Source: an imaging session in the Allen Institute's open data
# The inhibitory cells of visual cortex keep watching when the mouse stops playing

Four times in one hour, a mouse trained to report changes in a picture abandoned the task and ran. While it stood it caught 90 of 155 changes. While it ran it caught 1 of 80. Yet the inhibitory neurons of its primary visual cortex signalled the ignored changes as clearly as the caught ones, and they told the pictures apart better than before.

These abrupt switches expose a division of labour across the upper layers of the cortex. The deeper inhibitory cells held a steady level for as long as the mouse ran. Cells in layer 1, just under the surface, surged when it started and again when it stopped. Several of those surface cells stayed nearly silent through 4,800 flashed pictures and then came on strongly for a film.

## The circuit and the experiment

Inhibitory neurons are a minority in the cortex, but they govern when and where the excitatory majority can respond. Other work divides them into a few families. Parvalbumin (PV) cells inhibit cell bodies, and somatostatin (SST) cells inhibit dendrites. VIP cells mostly inhibit other inhibitory cells, SST cells above all. Layer 1 has its own inhibitory cells, which sit among the dendritic tips where input from distant brain areas arrives.

In this male mouse, nearly five months old, the calcium indicator jGCaMP8s was targeted to all inhibitory families at once. The Allen Institute imaged eight planes of a 400 µm square of visual cortex, from 22 to 286 µm deep, about eleven times a second. "Deep" here therefore means roughly the lower part of layer 2/3. This account follows 368 cell bodies. Their activity is given as ΔF/F, the percentage by which a cell glows above its baseline. Their molecular identities are unknown here, so every family name attached to them below is a guess.

The mouse, head-fixed on a running wheel, was late in training. One of eight natural pictures flashed for 0.25 s every 0.75 s, with grey in between, and a lick soon after the picture changed earned water. Five minutes of grey screen came before and after the hour of work, and ten showings of a 30-second film ended the session. The standing mouse began eagerly, catching 88% of changes in the first 35 minutes of the task but also licking at 29% of the repeats on which a change might have come. Later those figures fell to 32% and 3%.

## Inhibition rises with restlessness, before the mouse runs

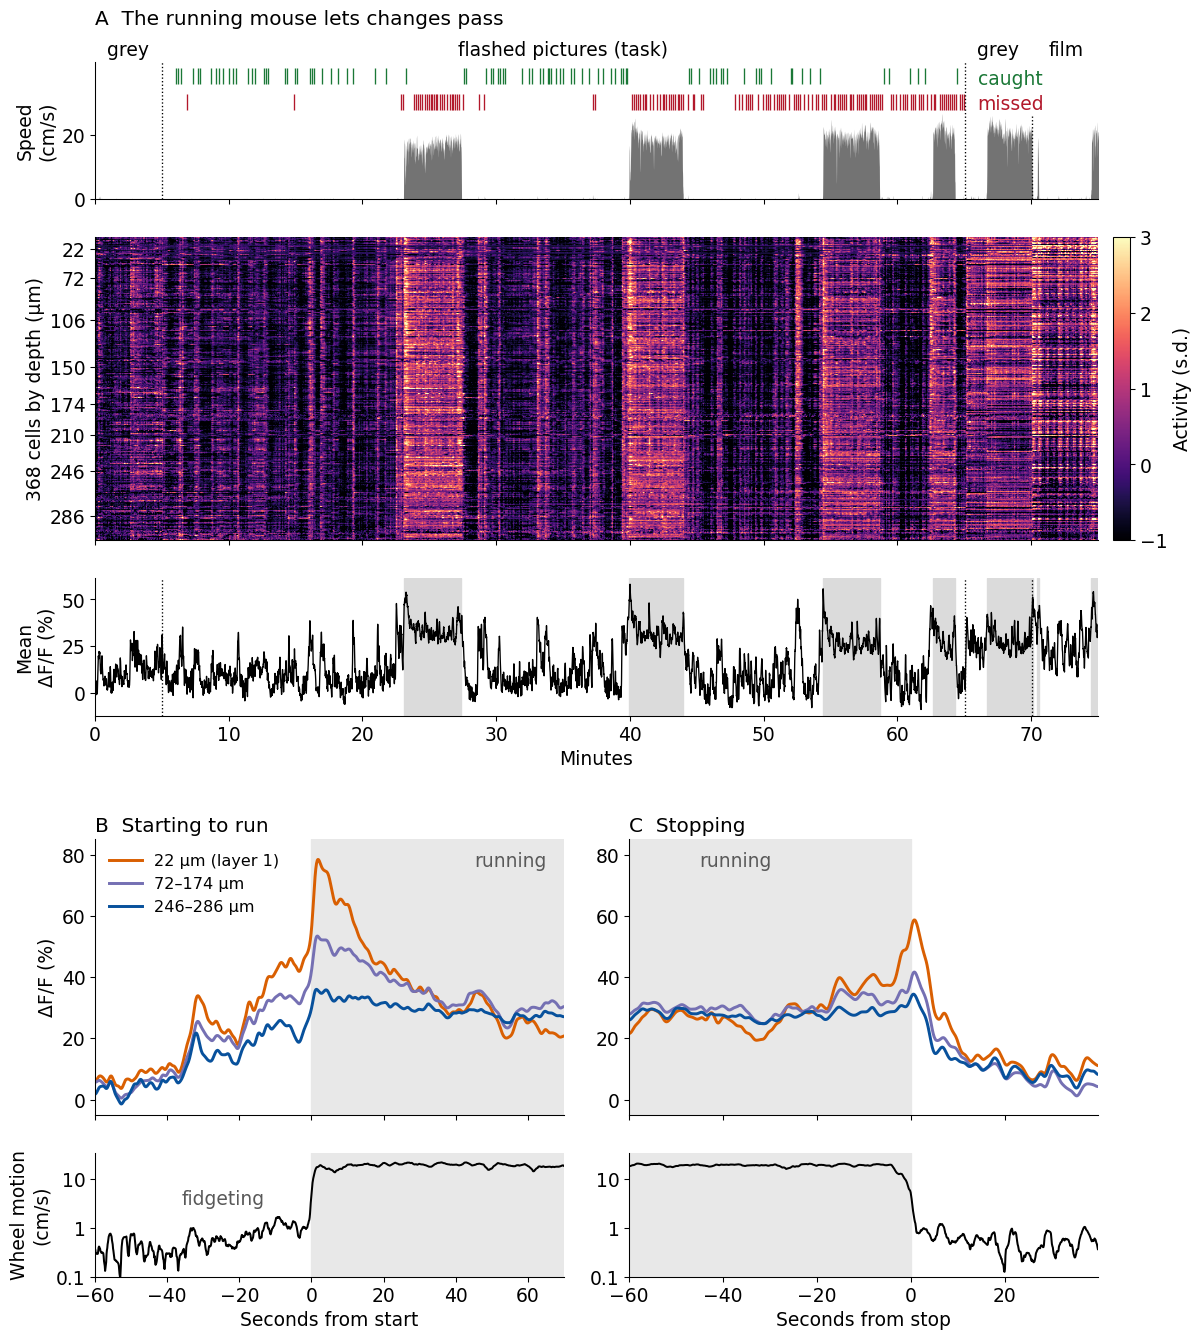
The four runs lasted 101 to 260 s, at about 18 cm/s, and each lifted almost the whole inhibitory population (panel A). Mean activity during the task went from 10% in stillness to 31% in running. Of the 368 cells, 318 were more active in all four runs, and only 7 were less active in all four. The glow of surrounding fibres cannot account for this, since 86% of cell bodies brightened more than their surroundings did.

The cells did not wait for the run. Their activity began to climb 16 to 35 s beforehand, as the mouse began to fidget almost continuously (panel B). Between 12 and 2 s before the start it already averaged 30%, although the wheel had hardly advanced. The cells' usual response to small movements accounts for about two-thirds of that rise. The climb did not commit the animal to running. The population entered this high state for more than five seconds on 25 occasions while the mouse stood, and only four of them led into a run. On the closing grey screen it was already at 26% in the standing mouse, and a further run took it only to 28%.

The cells therefore seem to follow a restless, probably aroused state, of which running is one outcome. Other work shows that cortical axons releasing acetylcholine and noradrenaline become active before a mouse walks (Reimer et al., 2016, Nature Communications), and that running excites PV, SST and VIP cells alike during visual stimulation (Pakan et al., 2016, eLife). No pupil measurement was available here, so arousal remains an inference and cannot be separated from the fidgeting itself.

## Layer 1 marks the transitions and deep cells hold the level

In the middle of a run during the task, cells at the top and bottom of the imaged column were equally active, at 27%. They differed at the run's two ends. In the first five seconds the 30 layer 1 cells reached 71%, and then relaxed with a time constant of about 20 s while the mouse kept running. The 107 cells at 246 to 286 µm reached only 34%. Measured from stillness, the opening surge was 4.4 times the sustained rise at 22 µm, 2.9 times at 72 µm, about twice between 106 and 174 µm, and 1.4 times in the two deepest planes. In the one run on a grey screen, layer 1 relaxed less, to 44% against 20% in the deep cells.

Unexpectedly, layer 1 surged again as the mouse stopped, to 53%, while the deep cells reached 31% (panel C). It was raised at all four stops, although at two of them the rise began 10 to 20 s earlier, at full speed. Slowing alone is an unlikely cause, because 21 brief slowdowns in mid-run barely moved these cells. Cells with a large starting surge tended to have a large stopping surge too (rank correlation 0.63). Surges did not need a run: restless spells in the standing mouse typically lifted layer 1 to 45%, and once to 72%.

Reimer and colleagues found that activity in noradrenaline axons fades after walking begins, whereas acetylcholine axons stay active throughout. A tempting guess is that surface cells follow the first kind of signal and deep cells the second. But that study described both signals as decaying when walking ends, so the stopping surge needs another source. Long-range input to layer 1 that accompanies a change of posture or action is one candidate. Whatever drives it, inhibition near the dendritic tips is probably stronger while behaviour is changing than during steady running.

## Two teams take turns within every flash

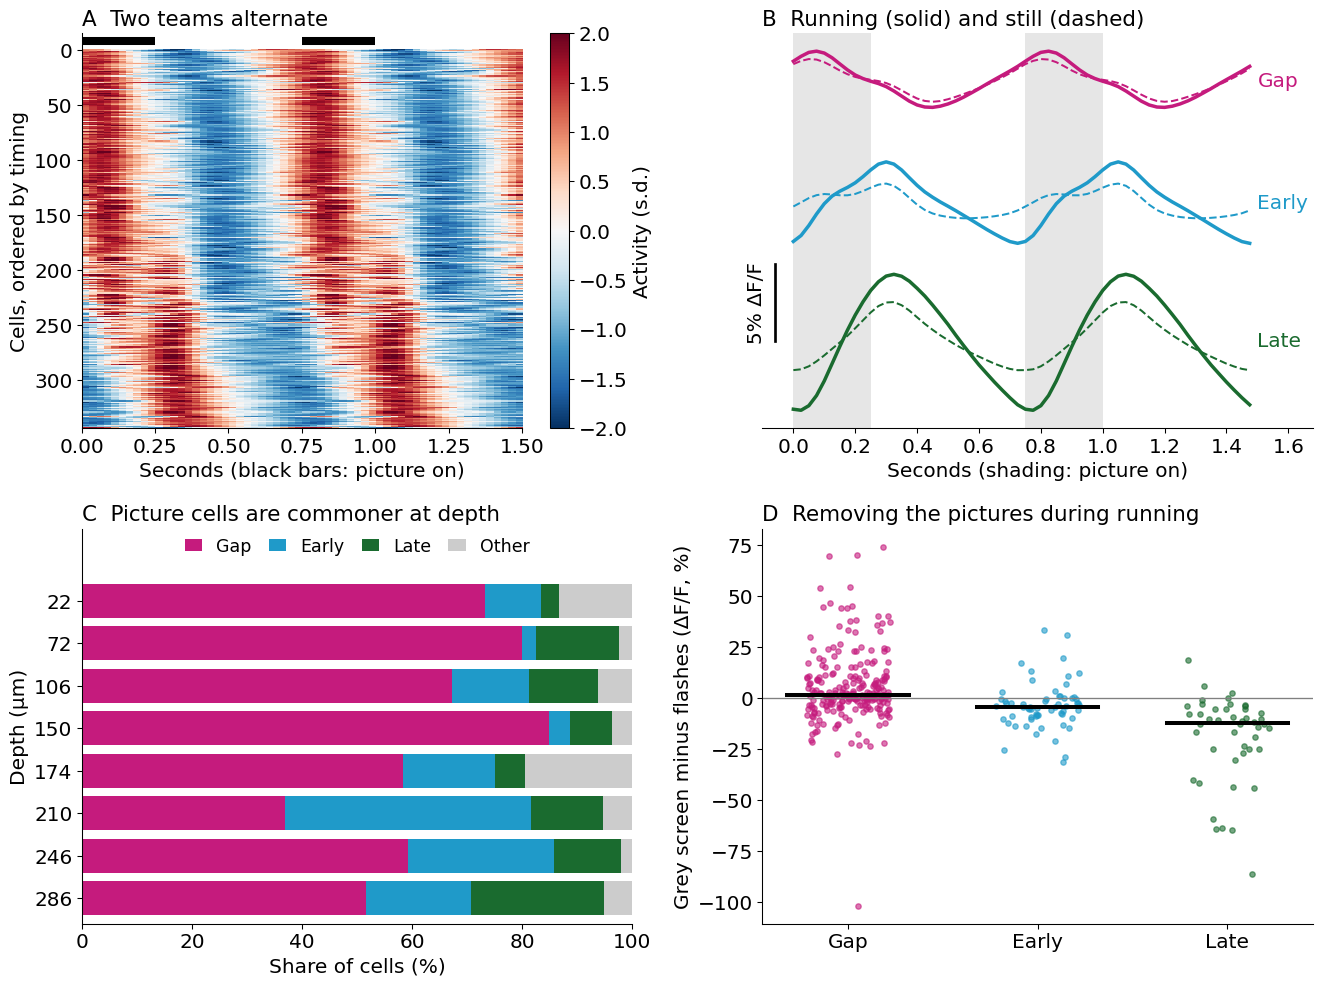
On top of these slow swings, 94% of the cells followed the rhythm of the flashes, and they formed two teams (panel A). The larger team, 236 "gap cells", climbed during the grey interval, peaked about 0.07 s after the picture appeared and fell while it was still on. The 108 "picture cells" rose during the picture and peaked at about 0.3 s. Between the first and second halves of the task, 95% of these cells stayed on the same team. The picture team ranged from 62 early cells, which rose promptly, to 46 late cells, which lagged them by a few tens of milliseconds (panel B). That subdivision is one of degree.

The balance shifted with depth (panel C). Picture cells made up 18% of the cells down to 150 µm and 46% of those from 210 µm down. A familiar picture thus lowers the activity of most superficial inhibitory cells while raising that of many deep ones.

The teams also differed in their need for something to look at (panel D). When the mouse made its one run in front of a blank grey screen, the median gap cell was as active as during running with flashes, 25% against 24%. The median early cell fell from 11% to 5%. The median late cell fell from 14% to under 1%, and 42 of the 46 late cells declined.

In this same task, identified VIP cells ramp up between familiar pictures and are suppressed by them (Garrett et al., 2020, eLife). SST cells respond to running during visual stimulation but hardly at all in darkness (Pakan et al., 2016). The late cells may therefore be SST cells, the early cells PV cells, and the alternation partly a product of mutual inhibition between SST and VIP cells. But gap cells are 64% of this sample, too many to be VIP cells alone, and they include most of layer 1. Their ramp need not be a prediction of the next picture. Because they stay active on plain grey, simple recovery from each picture's suppression could also produce it.

## The teams are still there on a blank screen

The cells fluctuated together even with nothing to see. During the opening grey screen, pairs in different planes had a mean correlation of 0.19. Distance mattered little: pairs less than 50 µm apart across the cortical surface correlated at 0.21, and pairs more than 300 µm apart at 0.17.

These fluctuations already carried the structure that the pictures would reveal. Pairs that varied together on grey also varied together around their average responses in the task. The two patterns of pairing correlated at 0.63, or 0.38 once the signal common to all cells was set aside. A cell's grey-screen activity alone, compared with that of cells in other planes, identified it as a gap or picture cell with 79% accuracy, where chance is 50%. Team membership thus looks like a standing property, probably set by shared inputs and cell type.

The teams did not behave as a seesaw, however, and the gap team was the more tightly knit. On grey, gap cells correlated with one another at 0.29 and with late cells at 0.11, while late cells correlated with one another at only 0.12. If the teams do inhibit each other, a common drive outweighs that inhibition over half a second and longer. During the task, one signal shared by nearly every cell accounted for 47% of second-to-second variation, and for 42% when running was left out.

## The cortex registers the changes that the mouse ignores

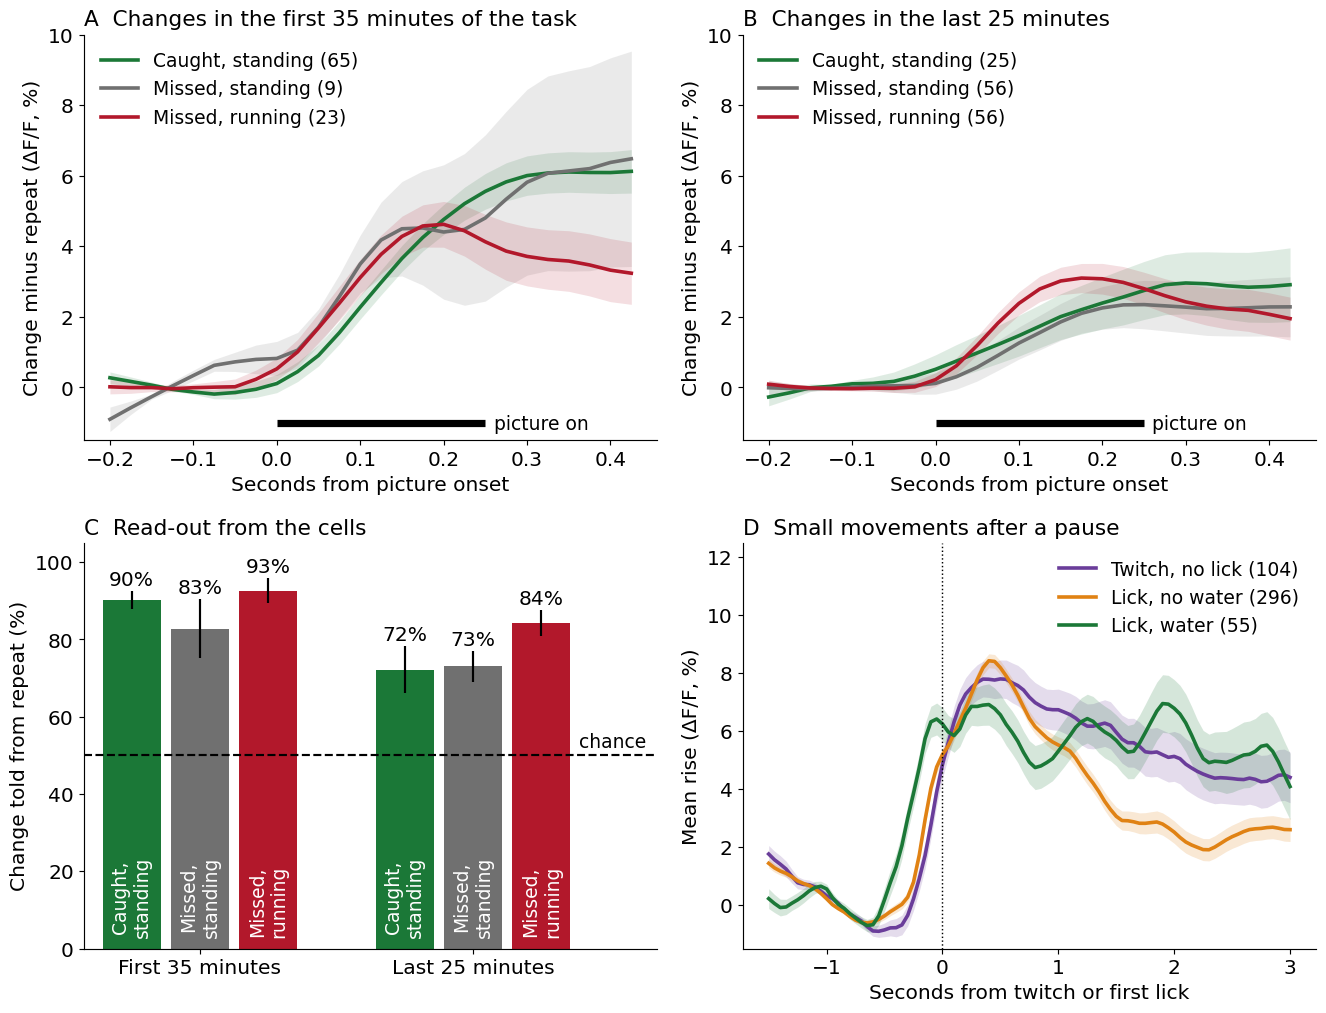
A changed picture drove 188 cells more strongly than the repeat just before it, and drove none reliably less. This extra response reached half its height within about 0.1 s, well ahead of the typical lick at 0.41 s. It appeared in 78% of picture cells and 41% of gap cells. Its likeliest source is a fresh set of excitatory inputs that the previous picture had not adapted.

The early response hardly depended on whether the mouse would act. Between 0.1 and 0.25 s, over the whole task, it averaged 3.5% for caught changes and 3.2% for changes missed while running, a difference within the noise. On single held-out flashes, the population distinguished a change from a repeat 86% of the time for caught changes and 89% for those missed while running. The pattern learned from the standing mouse still scored 85% in the running mouse, so the signal kept its form.

The response did fade as the hour wore on (panels A and B). In the standing mouse it halved, from 4.1% in the first 35 minutes to 2.0% in the last 25, when most changes were missed. Yet within either period, caught and missed changes looked alike: 4.1% against 4.3% at first, when there were only nine standing misses, and 2.2% against 2.0% later. In the later period the population distinguished them from repeats equally well, 72% and 73% of the time (panel C). Even at 0.3 to 0.4 s, caught changes had not pulled reliably ahead of standing misses. Waning motivation or slow habituation could explain the fading. A loss of image quality is unlikely, because the cells told the eight pictures apart as well late as early.

During running the cells gave a sharper account of the screen. Picture cells doubled their swing with each flash. The population identified which of the eight pictures was showing on 54% of repeated flashes during running and 27% during stillness, against a chance level of 12.5%, although a wider pupil or steadier gaze could contribute. The cells also shared less noise, with pair correlations falling from 0.33 to 0.11. That fall may mostly reflect the end of stop-and-go fidgeting, since it was barely present on the closing grey screen (0.18 against 0.16).

Strong inhibitory activity did not in itself prevent detection. The standing mouse caught 14 of 26 changes that arrived during the high state and 76 of 127 at other times, although within a given stretch of the session misses followed slightly higher activity. The running mouse most likely failed beyond this circuit, in the will or the ability to lick while running. Excitatory cells were not recorded, so this does not prove that the signal left visual cortex intact.

## A twitch recruits about as much inhibition as a reward

The standing mouse was rarely quite still, and its small jolts of the wheel predicted about half the variance in mean inhibitory activity. After a pause of at least 1.5 s, a twitch with no lick raised the population by 7.4% and reliably recruited 90% of cells (panel D). The longer the pause, the lower the cells had sunk and the larger the rise, from 4% after pauses of at least half a second to 11% after at least three. Twitches on the grey screen also raised activity, by 5.0%. The rise lasted seconds and had the same sign in nearly every cell, which is hard to explain by the brain slipping out of focus.

Licks looked like one more kind of twitch, and 97% of unrewarded licks came with a jolt. After the same 1.5 s pause they raised activity by 7.2% in the following second, and they favoured the same cells as lickless twitches did (correlation 0.84). Rewarded licks raised it by 5.9%, not reliably different from either, even though they began a bout of about 14 licks rather than 2. Only 20 cells responded more to rewarded than to unrewarded licks. Activity did stay higher two to three seconds after a reward than after an unrewarded lick, 5.3% against 2.4%.

Reward activates most VIP cells across the cortex during early learning of an auditory task, with a slower time course in visual cortex (Szadai et al., 2022, eLife). This mixed population in a practised mouse showed no widespread reward burst beyond what movement produced. Its lingering activity could be a slow reward signal, or a response to drinking and to the new picture. The fast common drive more probably comes from motor-related input, or from the brief arousal that accompanies each movement.

## Some layer 1 cells wait for the film

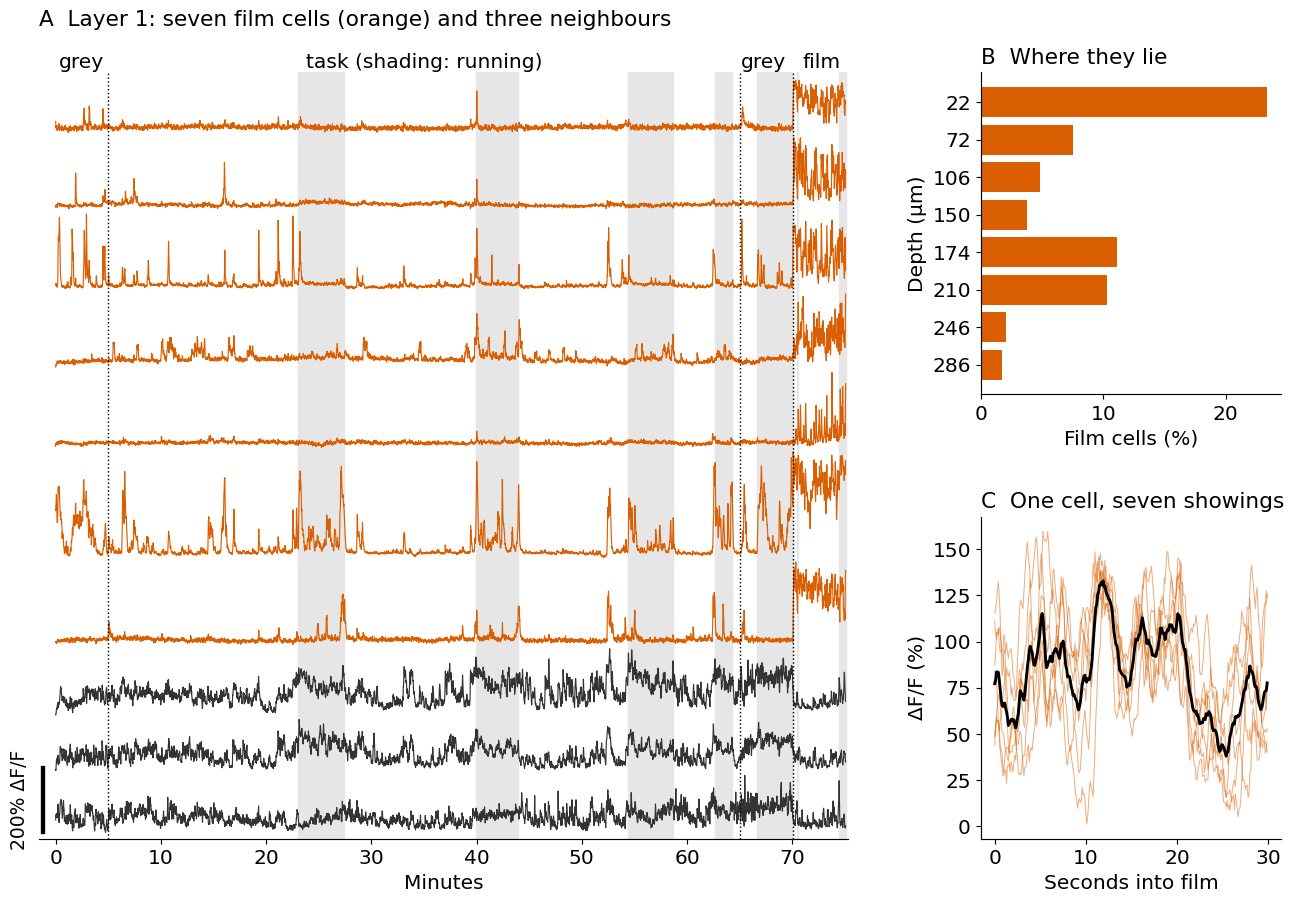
The film drove repeatable responses in 91% of all cells, but it transformed a few. Twenty-five "film cells" held an average level during the film that they had reached for less than 5% of the task, and that was more than twice their level on the preceding grey. They included 7 of the 30 layer 1 cells and 18 of the 338 cells below (panels A and B).

The median activity of the seven in layer 1 was 6% during the task, 3% on the closing grey and 88% during the film. As a group they switched on within half a second of its first frame and stayed on through seven successive showings in which the mouse did not run. In the task they had been largely confined to rare bursts, several of them at the start or end of a run. Meanwhile eight other layer 1 cells, and about a quarter of the cells below, fell to less than half the level they had held while the mouse stood before the closing grey. The film changed which surface cells were active.

The mouse stopped running just as the film began, so arousal may contribute. It is unlikely to be the whole explanation, because these cells rose and fell at the same moments in each showing (panel C; median correlation between showings 0.48). Their surroundings typically brightened less than a tenth as much as they did.

In auditory cortex, layer 1 cells that express the marker NDNF deliver prolonged inhibition to dendrites, change their responses with experience and are held in check by SST cells (Abs et al., 2018, Neuron). The film cells might be of this kind. They could require visual motion, or continuous input, or a stimulus less familiar than the task pictures, and this session cannot separate those possibilities. It does show that a layer 1 cell which looks almost unresponsive to still pictures can be strongly visual.

## How far this goes

These observations come from one patch of cortex in one mouse, with four runs during the task and only the top plane safely in layer 1. Calcium reports spiking slowly, and differently in different cell types, so sizes and fine timing are approximate. The firmest results rest on hundreds or thousands of events: the two alternating teams, the response to small movements, and a change signal that persists when the mouse does not respond. The stopping surge and the film cells are the most surprising results, and they most need to be seen again in other animals.

